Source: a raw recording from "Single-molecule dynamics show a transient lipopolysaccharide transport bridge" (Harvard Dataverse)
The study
The authors label one subunit of the machine at a time (LptA, B, C, D or E) in bacteria, inferred to be live Escherichia coli, and film single molecules by TIRF, which lights only the side of each cell next to the coverslip. By general knowledge, these proteins carry LPS from the inner to the outer membrane.

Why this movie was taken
It is one of several recordings of labelled LptA, the periplasmic subunit, in cells with arabinose-inducible extra wild-type LptC, here induced (concentration unknown); others are uninduced controls. Yellow to white is LptA (tag and dye unknown). Blue is one inverted phase-contrast still taken about 19 s earlier and repeated in every frame, so it cannot show change and may be offset. There are 150 frames, 0.10 s apart, from the start of a 51 s recording, with no stimulus during the movie. The crop is 30.7 µm wide, lightly smoothed and background-subtracted, without bleach or drift correction; brightness and spot counts cannot be compared between movies. Spots can vanish by bleaching, blinking or leaving the lit zone, and some may be dye on the glass.

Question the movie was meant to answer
How do LptA molecules move or stay in place when extra LptC is induced, compared with uninduced cells?

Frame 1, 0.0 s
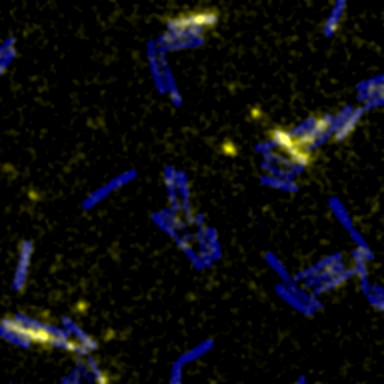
These rod-shaped bacteria, probably live E. coli, build LPS at the inner membrane and must carry it across the periplasm to the cell surface. In other work, LptB, F and G use ATP to extract LPS and pass it to LptC; LptA then forms a bridge to LptD and LptE in the outer membrane. LptA has no membrane anchor, so a free molecule should diffuse through the periplasm, while one held in a complete bridge should barely move. Induced LptC might give LptA more docking sites on the inner membrane, or draw it away from complete bridges; following single molecules tests which state they occupy.

At the start, LptA signal is very uneven between cells: a few carry bright, elongated signal along much of their length with brighter patches within it, while most neighbours show little. This probably reflects uneven labelling or labelled LptA content, and it does not report LptC level. The elongated signal could be many bound molecules overlapping, or mobile ones blurred during the exposure, so one frame cannot separate bridged from free LptA. Compact spots well away from any cell are probably dye on the glass, useful as a reference for what stationary looks like.

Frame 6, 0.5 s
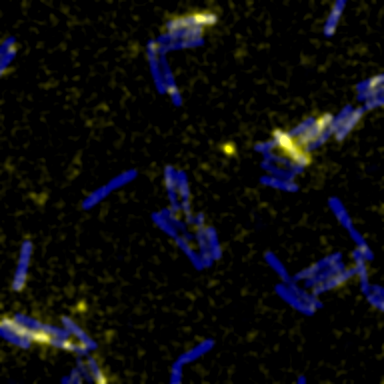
Within the brightest cells, LptA seems to occupy at least two kinds of state: some stays in one region while the rest redistributes within tenths of a second. In the bright cell lying across its neighbours' ends, the strongest patch remains in the same half for the whole 0.5 s, and the uppermost bright cell also keeps its patch at one place in one half, about a micrometre from that pole. This fits LptA held in bridges or on LptC, but crowded molecules replacing one another could look the same. In the cell beside the crossing one, a patch spreads out after 0.1 s and a compact one reappears nearer its far end at 0.5 s. A freely diffusing periplasmic protein could cover much of a micrometre per frame, so mobile LptA would blur this way, though blinking could also contribute.

One off-cell spot fades out by 0.3 s without moving, probably by bleaching or detachment, while a brighter one stays put. The persistent spot argues against stage drift, but the interval cannot show an LptC effect.

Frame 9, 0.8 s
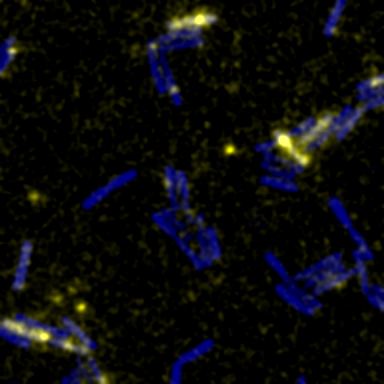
LptA again shows both behaviours, and the persistent kind is now the clearer one. In the bright cell lying across its neighbours, one patch holds the same half from 0.5 to 0.8 s, and the cluster at the lower left keeps a patch at one site that dims at 0.7 s and is compact again at 0.8 s. A free periplasmic LptA should have spread away within a frame or two, so these sites probably hold bound LptA, in bridges or on LptC. Several molecules overlapping or exchanging at one site remain possible.

In the cell beside the crossing one, the compact patch near its far end gives way to diffuse signal by 0.8 s. That fits release into a mobile pool, but bleaching or blinking of a few dyes would look similar.

Faint spots sharpen or appear away from cells and then stay put, probably dye or shed protein on the glass. Immobility alone therefore does not prove that LptA is in a bridge.

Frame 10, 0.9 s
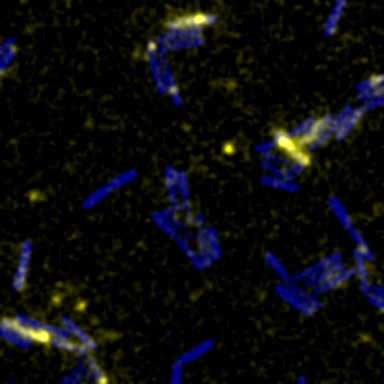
LptA stays concentrated at the same main sites for another 0.1 s, while the signal around them redistributes. In the crossing cell the strongest patch keeps its half but stretches along the cell toward its middle, and the lower-left cluster's patch brightens in place. The simplest reading is a held population, in bridges or on LptC, with mobile LptA blurring around it. A one-frame change this small could equally be blinking or overlap of several molecules, so I would not call it release or binding.

The sparsely labelled cells are more informative, because fewer molecules overlap. In the bent group below the uppermost bright cell, two compact spots, one near the bend and one near the far end, keep their places. These are probably one or a few held LptA molecules, though dye on the glass beneath a cell would look the same. The spot on the cell at the left edge fades, by bleaching, blinking or movement; one frame cannot tell which.

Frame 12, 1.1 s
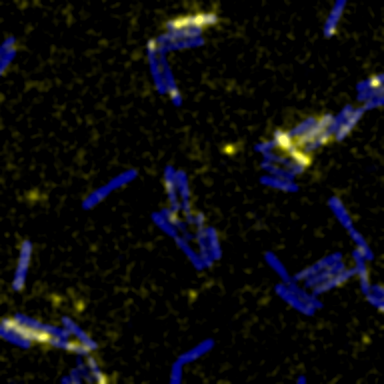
In one cell of the right-edge group, LptA switches between compact and spread signal near one place: it is compact at 0.8 s, spread along the cell at 0.9 s, gathered again at 1.0 s and brighter still at 1.1 s. Capture by LptC or a bridge would gather it like this, but so would a dye switching back on or a molecule entering the lit zone. Two frames cannot separate the binding partners. In other work a lone single-helix protein in the E. coli inner membrane diffuses at about 0.2 to 0.4 µm²/s (PMC4276291), so LptA on LptC alone should wander most of a micrometre in a second. A complete bridge should be more nearly pinned, as should LptA docked only on LptD/E (PMC9972910), because an outer-membrane protein such as FepA stays within about 0.2 µm (PMC5147803). Wandering over the next second is therefore the useful test.

The uppermost bright cell gains a second patch in its other half, present at both 1.0 and 1.1 s. In the crossing cell the stretch seen at 0.9 s has receded, leaving the persistent patch and signal toward the other end, so that stretch was probably transient mobile or blinking LptA. The bent group's two spots still hold.

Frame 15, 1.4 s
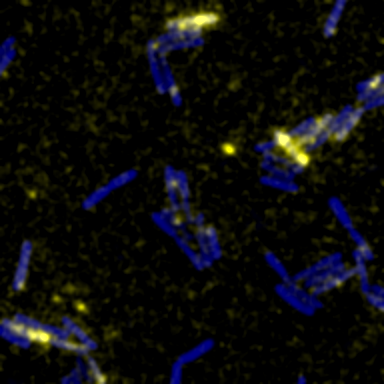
The compact LptA spot in the right-edge group passes part of the wandering test: it keeps its site through 1.3 s, then dims and stretches along the cell at 1.4 s. Free LptA would not stay put for about 0.3 s, so it was probably held. The stretch could be release, slow drift on LptC or a second molecule nearby; so brief a hold cannot distinguish LptC from a complete bridge.

In the crossing cell, LptA now has two lasting concentrations: the old patch holds, while signal toward the other end persists and tightens into a compact spot by 1.4 s. Recruitment to a binding site would do this, as would fewer overlapping molecules. The uppermost cell's signal is again weighted to one half, so its second patch was short-lived.

In the bent group, the spot near the bend fades almost in place, favouring bleaching or blinking over travel along the cell, while the far-end spot remains, dimmer. The fixed off-cell spot also dims and recovers, so brightness alone cannot report binding.

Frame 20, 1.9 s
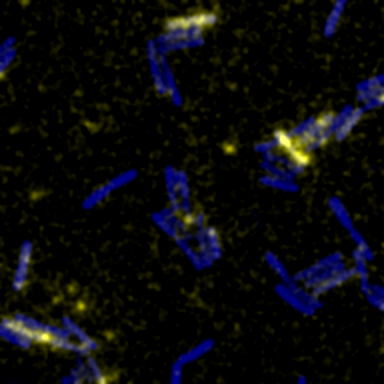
LptA keeps its longest-lived sites while shorter-lived ones are lost, as expected if holds vary in duration, although dye loss would thin the spots in the same way. In the crossing cell, both concentrations, one toward each end, last through 1.9 s; the newer one broadens and dims around 1.5 to 1.6 s, then strengthens at the same end. That return favours repeated occupancy or several overlapping molecules over one permanently fixed LptA. The lower-left cluster also keeps its patch, now smaller.

In the uppermost bright cell, the concentration in one half gives way to dimmer, more even signal by 1.9 s, consistent with release into a mobile pool or bleaching of held molecules. The right-edge group's spot is gone by 1.7 s without a clear path, so it cannot separate slow drift on LptC from dye loss. The bent group's far-end spot also fades in place. In the central group, one spot strengthens by 1.7 s and stays put to 1.9 s, probably another brief hold.

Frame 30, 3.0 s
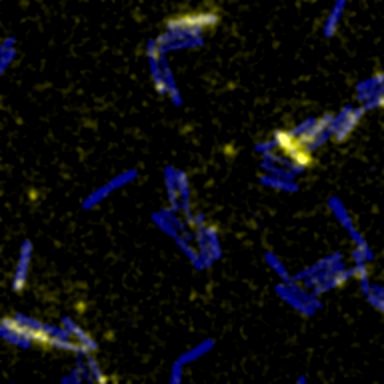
LptA keeps returning to a few sites in the bright cells, which fits binding partners that stay put while the molecules on them turn over. The crossing cell has held a concentration toward each end for over a second: the balance tips toward one end at 2.4 s and the other at 2.7 s, and by 3.0 s the signal between them is weaker. The lower-left cluster's patch spreads out by 2.4 s, then is compact again at the same site at 2.7 s. LptA rebinding a bridge or a slow-moving LptC could do this. So could dye blinking, since an off-cell spot also flickers in place.

In the uppermost bright cell, LptA is now held at a new place. A compact spot roughly 1 µm from the earlier concentration keeps its site from 2.1 to 2.7 s, then gives way to nearly even signal by 3.0 s. Release from one site and brief capture at another would do this, as would one molecule lighting up after another is lost.

The bent group also gains LptA at new places. A spot present from 2.4 s, dimmer by 3.0 s, lies about 0.7 µm along the outer cell from the first one at the bend. A second, clear by 3.0 s, is about 1 µm from the earlier far-end spot, apparently on the neighbouring cell. These are probably different molecules, so they do not show that the earlier sites were reused. An isolated rod above the lower-left cluster gains a similar spot near one end from about 2 s.

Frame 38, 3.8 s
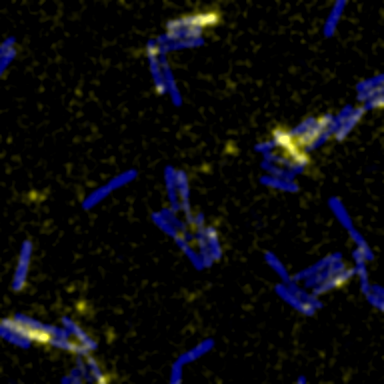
LptA in the uppermost bright cell has moved from an even spread to a hold at one end. A compact spot forms at the pole at 3.2 s, and the signal stays weighted there through 3.8 s. Capture by LptC or a bridge near the pole would explain it; several molecules overlapping there, or entering the lit zone, would too.

In the crossing cell, the two concentrations now diverge: one holds while the other loses signal unevenly after 3.1 s. Separate turnover at each site fits, as does bleaching.

The central group's spot persists but shifts 0.3 to 0.4 µm along its cell between 3.2 and 3.8 s, while a nearby off-cell spot shows no matching shift. That could be slow drift of LptA on LptC, although a second molecule lighting up nearby is equally possible.

The bent group's two newer spots both last through this interval on the outer cell, one since 2.4 s and one since about 2.8 s. Free LptA would have spread within a frame or two, so these are probably bound molecules rather than repeated blinks at the earlier sites.

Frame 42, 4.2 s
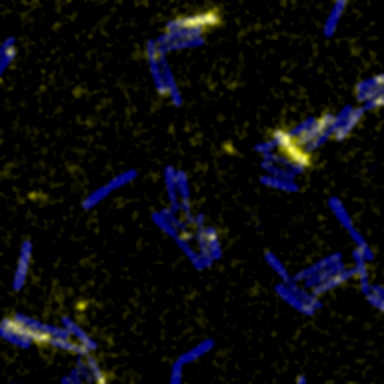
LptA in the central group is carried slowly along its cell. Its spot moves on by about 0.25 µm between 3.8 and 4.2 s and now lies about 0.6 µm from its place at 3.2 s, while off-cell spots stay fixed. LptA riding on LptC in the inner membrane would do this; a complete bridge should stay nearer one place. Hand-over between neighbouring molecules remains possible.

In the crossing cell, the end that was losing signal at 3.8 s strengthens at 3.9 s and forms a compact spot at 4.0 and 4.1 s; by 4.2 s the opposite patch has dimmed and the balance favours the regained end. This weakens bleaching alone as the explanation for the earlier loss, but a gain of 0.2 to 0.3 s could be chance crowding of mobile LptA as well as refilling of a site. The opposite changes need not mean that molecules travelled between the ends.

Elsewhere, holds loosen. The uppermost bright cell's signal spreads along it at 4.0 and 4.1 s before partly regaining its end bias, so the polar hold was not fixed. In the bent group, the spot near the bend is almost gone by 4.2 s. In the lower-left cluster, the patch dims at 4.2 s as signal brightens toward the other end, but one frame cannot separate release from a flicker.

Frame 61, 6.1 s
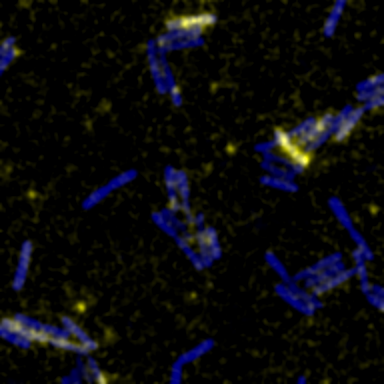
LptA's longest hold so far ends abruptly. The lower-left cluster's patch, only dimmed at 4.2 s, is bright again by 4.3 s and keeps its original site to within about 0.1 µm until 5.1 s, then is lost within a single frame by 5.2 s. Apart from short dips, that site has been occupied since the start, about 5 s. Release from a bridge or LptC into the mobile pool would end it this sharply, as would bleaching of the last dye. The dips, and a brief return of signal near the site at about 5.9 s, leave blinking or rebinding possible.

In the uppermost bright cell, the polar hold is gone by 4.5 s, and a compact spot about 2 µm away is present from about 5.3 s and still there, weaker, at 6.1 s. LptA is thus held at changing places in this cell. The crossing cell instead keeps a concentration toward each end, with fluctuating balance.

In the bent group, a new spot from about 4.4 s lies about 1 µm from the one that had lasted on the outer cell, apparently on the inner cell of the lower arm, so it is probably a different LptA molecule. It wanders by 0.3 to 0.4 µm without spreading into blur, and the central group's spot has crept to about 0.9 µm from its place at 3.2 s. Both look bound but not pinned.

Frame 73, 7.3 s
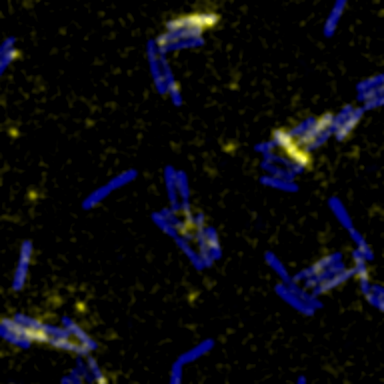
LptA in the uppermost bright cell changes where it is held. The concentration just off mid-cell, at the same site since about 5.3 s, lasts to 6.9 s, has softened into near-even signal by 7.1 s, and by 7.3 s the signal is strongest toward one end, about 2 µm away. Release, spread through the periplasm and capture elsewhere would produce this order, and free LptA could cross that distance in time. Loss of one dye while another molecule binds or lights up near the end fits equally well.

The crossing cell turns over faster: LptA favours a site nearer mid-cell at 6.5 s, one end at 6.7 s, and is shared again at 6.9 s. Such rapid reversals suggest overlapping molecules or blinking, so I would not read them as travel.

The bent group's LptA is steadier. A spot appears at about 6.2 s on a cell of the upper arm, beside the bend, and does not move at all, while the one on the inner cell of the lower arm persists and shifts by only about 0.2 µm. They are probably bound, in bridges or on LptC. But an off-cell spot that appears at 6.3 s stays just as fixed, so immobility still cannot identify the partner.

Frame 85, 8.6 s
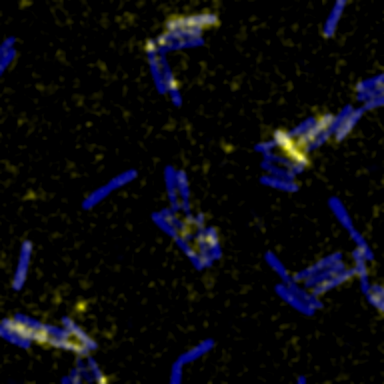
LptA in the bent group now separates into a pinned and a creeping spot. The one on the upper-arm cell beside the bend has stayed within a few hundredths of a micrometre since about 6.2 s, as fixed as off-cell dye. The one on the inner lower-arm cell has crept about 0.45 µm toward the bend since 6.3 s and is clearer at 8.2 and 8.6 s. Stage movement cannot explain the difference. A complete bridge, or dye beneath the cell, fits the pinned spot; LptA on an inner-membrane LptC complex fits the creeping one. A third compact spot is clear at the outer side of the bend at 8.6 s, too new to call binding.

The uppermost bright cell's LptA does not stay at the end where it gathered at 7.3 s. Its signal favours the opposite half by 7.8 s, then is nearly even along the cell from about 8.0 to 8.6 s, and dimmer at the end, so any capture was brief; chance overlap of mobile molecules would explain it as well. The dimming could be bleaching or exit from the lit zone.

The crossing cell's balance keeps reversing, with no lasting shift. One off-cell spot persists through 8.0 s and is gone by 8.2 s without moving, so dye loss or detachment can mimic abrupt release from a binding site.

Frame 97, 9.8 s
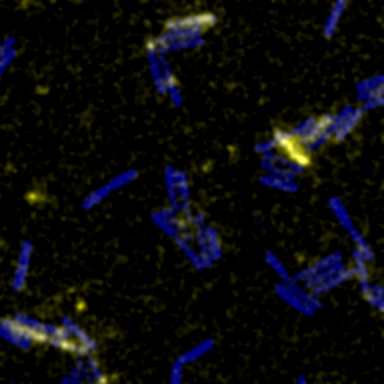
LptA shows pinned and drifting holds side by side. In the bent group, the spot at the outer side of the bend, too new to interpret at 8.6 s, lasts through 9.8 s within about 0.15 µm, and the upper-arm spot beside the bend is still fixed. LptA on the inner lower-arm cell brightens at 9.4 s and softens by 9.8 s while creeping another 0.25 µm, so it is bound but not pinned, as expected on an inner-membrane LptC complex. Dye on the glass is unlikely for the moving spot but still possible for the fixed one.

In the central group, the slowly moving spot stretches along its cell by 8.8 to 9.0 s and is lost by 9.2 s, after about 7 s in which it travelled nearly 1 µm. A compact spot about 2.5 µm away, where other cells meet, peaks at about the same time and then fades. This is probably loss of one molecule and brief capture or blinking of another, not travel. The lower-left cluster gains a compact spot on the cell beyond its old site from about 9.2 s.

LptA in the uppermost bright cell leans slightly toward one end at 9.4 and 9.8 s, but not at 9.6 s, so overlap of mobile molecules explains it as well as short occupancy. The crossing cell's balance still reverses.

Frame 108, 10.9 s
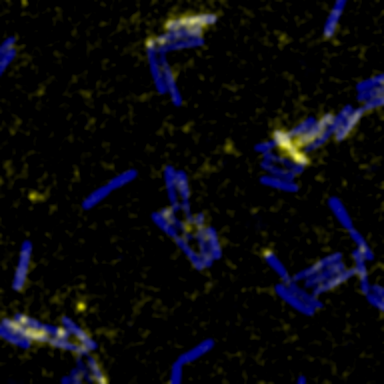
Several LptA holds persist while others weaken. In the bent group, the upper-arm spot beside the bend has been fixed for nearly 5 s, and the spot at the outer side of the bend has lasted over 2 s, as a bridge would allow; dye beneath the cell still could too. The inner lower-arm cell's LptA dims by 10.0 to 10.2 s, is compact again near the same place at 10.4 s, then weakens almost to background by 10.9 s. Blinking, a turn out of the lit zone, or rebinding followed by bleaching or release would explain this; no path of escape is visible. The lower-left cluster's newer spot also fades at about 10.6 s, after a hold of about 1.4 s.

A nearly unlabelled cell in the lower-right group gains a compact spot at its pole, present from 10.6 to 10.9 s but not at 10.5 s. It may be LptA newly bound or entering the lit zone, or a dye landing on the glass; it is too new to call a hold.

The uppermost bright cell's LptA loses its slight end bias by 10.9 s. The crossing cell's balance still reverses within 0.2 s, and it ends dimmer.

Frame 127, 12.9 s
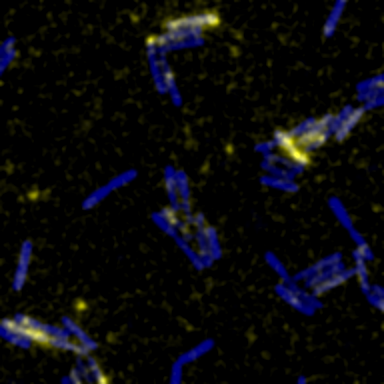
LptA's slow travel is now clearest on the inner lower-arm cell of the bent group. Signal there builds again from about 11.2 s, and by 12.9 s the spot is about 0.5 µm farther toward the bend and about 1.2 µm from its place at 6.3 s, with no jump between brighter spells. This is probably one molecule, or successive ones on the same carrier. Its spread with time corresponds to a few hundredths of µm²/s, roughly ten times slower than a lone helix in the inner membrane (0.2 to 0.4 µm²/s; PMC4276291), as might suit LptA on LptC docked with LptB, F and G. Outer-membrane FepA stays within about 0.2 µm (PMC5147803), so a pinned bridge fits this spot poorly.

The upper-arm spot beside the bend, by contrast, has been fixed for nearly 7 s; a bridge or dye on the glass would do this. The outer-bend spot lasts to 11.9 s, is absent at about 12.2 to 12.4 s and returns at 12.6 s within 0.2 µm, so blinking or a new occupant is possible.

The polar spot in the lower-right group fades without moving and is gone by 11.8 s, so it lasted about a second. In the uppermost bright cell, LptA shifts toward one end by 12.5 s and is compact there at 12.9 s, another return to that pole. The lower-left cluster's separate patches give way to one elongated concentration, consistent with turnover.

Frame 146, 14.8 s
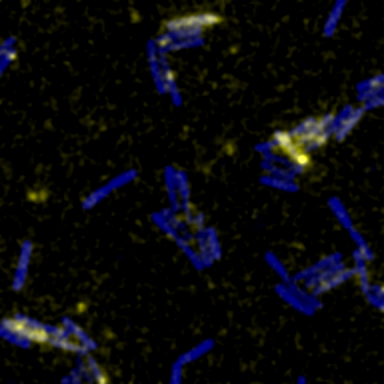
One LptA hold ends while a pinned one outlasts it. In the bent group, the spot at the outer side of the bend is still bright at 13.5 s and lost by 13.9 s, about a second after it reappeared. Release from a bridge would do this, but loss without visible travel fits bleaching equally well. The upper-arm spot about 1 µm away stays fixed, now for over 8 s, as a complete bridge or dye beneath the cell would.

On the inner lower-arm cell, the creeping spot slows and keeps within about 0.2 µm from 12.9 to 14.8 s, so a bound LptA can alternate between drifting and nearly stationary spells. A second spot about 1 µm away, on the outer cell, is clear only from about 13.8 to 14.5 s before weakening.

Next to the crossing cell, another LptA spot travels slowly along a neighbouring cell, about 0.5 µm from 13.9 to 14.8 s. It stays compact as it moves, as a molecule on an inner-membrane carrier would.

LptA in the uppermost bright cell favours the same pole until 14.5 s, then evens out. The crossing cell's balance still reverses within 0.3 s, so its compact end spot at 14.8 s is too new to call capture.

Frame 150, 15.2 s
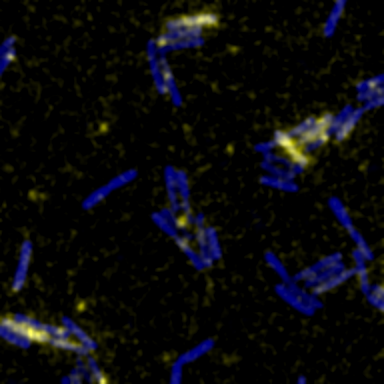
LptA in the crossing cell does not stay at the end where it was compact at 14.8 s. The spot broadens along the cell by 15.0 s, and by 15.1 to 15.2 s the signal is spread along the cell without an end peak. Release into a mobile pool would look like this, as would blinking among overlapping molecules, so that spot was not a lasting capture.

On the neighbouring cell, the travelling LptA spot moves on another 0.4 µm and is now about 1 µm from its place at 13.9 s, still compact: bound to something that moves. In the bent group, the upper-arm spot beside the bend is still fixed after 9 s, while the inner lower-arm cell's spot is dimmer from 15.0 s with no clear path of escape, leaving release and bleaching equally possible. In the central group, LptA signal builds from about 15.0 s and is compact by 15.2 s where cells meet, perhaps newly bound. However, an off-cell spot that appears at 14.9 s stays just as fixed.

This induced recording therefore shows pinned, slowly drifting and rapidly redistributing LptA; which of these extra LptC promotes needs the uninduced comparison.

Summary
LptA is the periplasmic part of the bridge that carries LPS from LptC to LptD/E in the outer membrane. In other work, LptB, F and G power this transport with ATP. Over 15.2 s, LptA showed three behaviours. Some was pinned: a spot on an upper-arm cell of the bent group stayed within a few hundredths of a micrometre from about 6.2 s to the end, and the lower-left cluster kept a patch at one site, with short dips, from the start to 5.1 s, then lost it in one frame. Some stayed compact but drifted slowly: about 1.2 µm along the inner lower-arm cell between 6.3 and 12.9 s, nearly 1 µm in the central group between about 1.5 and 9 s, and about 1 µm beside the crossing cell between 13.9 and 15.2 s. The rest redistributed within tenths of a second: the crossing cell's balance between its ends often reversed, losing memory within 0.2 to 0.3 s. The uppermost bright cell held LptA at several places in turn, including one pole at 3.2 to 4.2 s and 12.5 to 14.5 s. A few cells carried most of the labelled LptA. Bleaching and blinking contribute an unknown share.

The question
With extra LptC induced, compact LptA mostly drifts slowly rather than staying pinned. Isolated spots on cells that lasted about a second or more were followed in the same way in six recordings. In four induced ones, only about 7 to 18% were fixed (27 to 147 spots each), and the typical displacement in 0.5 s was 0.2 to 0.26 µm. In two uninduced ones, about 74 and 86% were fixed (34 and 14 spots), with displacements of 0.07 to 0.1 µm, no more than dye on the glass. The difference survived changes of detection and linking limits. It fits extra LptC drawing LptA out of pinned bridges onto mobile LptC in the inner membrane. The support is moderate: there are only two controls, crowding can inflate apparent motion, some fixed spots may be dye under cells, and the partner of LptA is not seen. Very fast LptA is blurred, so its share cannot be compared.

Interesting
1. The drifting LptA is slower than a lone inner-membrane helix. The inner lower-arm spot spread at a few hundredths of µm²/s, against 0.2 to 0.4 µm²/s for a single-helix protein (PMC4276291), yet it travelled much farther than the roughly 0.2 µm confinement of an outer-membrane receptor (PMC5147803). LptA on LptC docked with LptB, F and G would suit both. Confidence that it drifts is high; that this is its carrier is low. Co-tracking LptF or LptD with LptA would test it.

2. The uppermost bright cell holds LptA for about 0.7 to 2 s at several different places and returns to one pole. Release and recapture could do this, but so could different molecules binding or lighting up in turn. Confidence that the concentrations are real is moderate; that the pole is special is low. Mapping positions over many cells beside a freely diffusing periplasmic protein would test it.

3. Labelled LptA differs strongly between neighbours throughout. Variable expression or dye entry through the outer membrane could cause this. The difference is clear, its cause unknown. A genetically encoded LptA tag, with an LptC reporter in the same cells, would separate these causes and show whether local LptC level tracks how much LptA drifts.

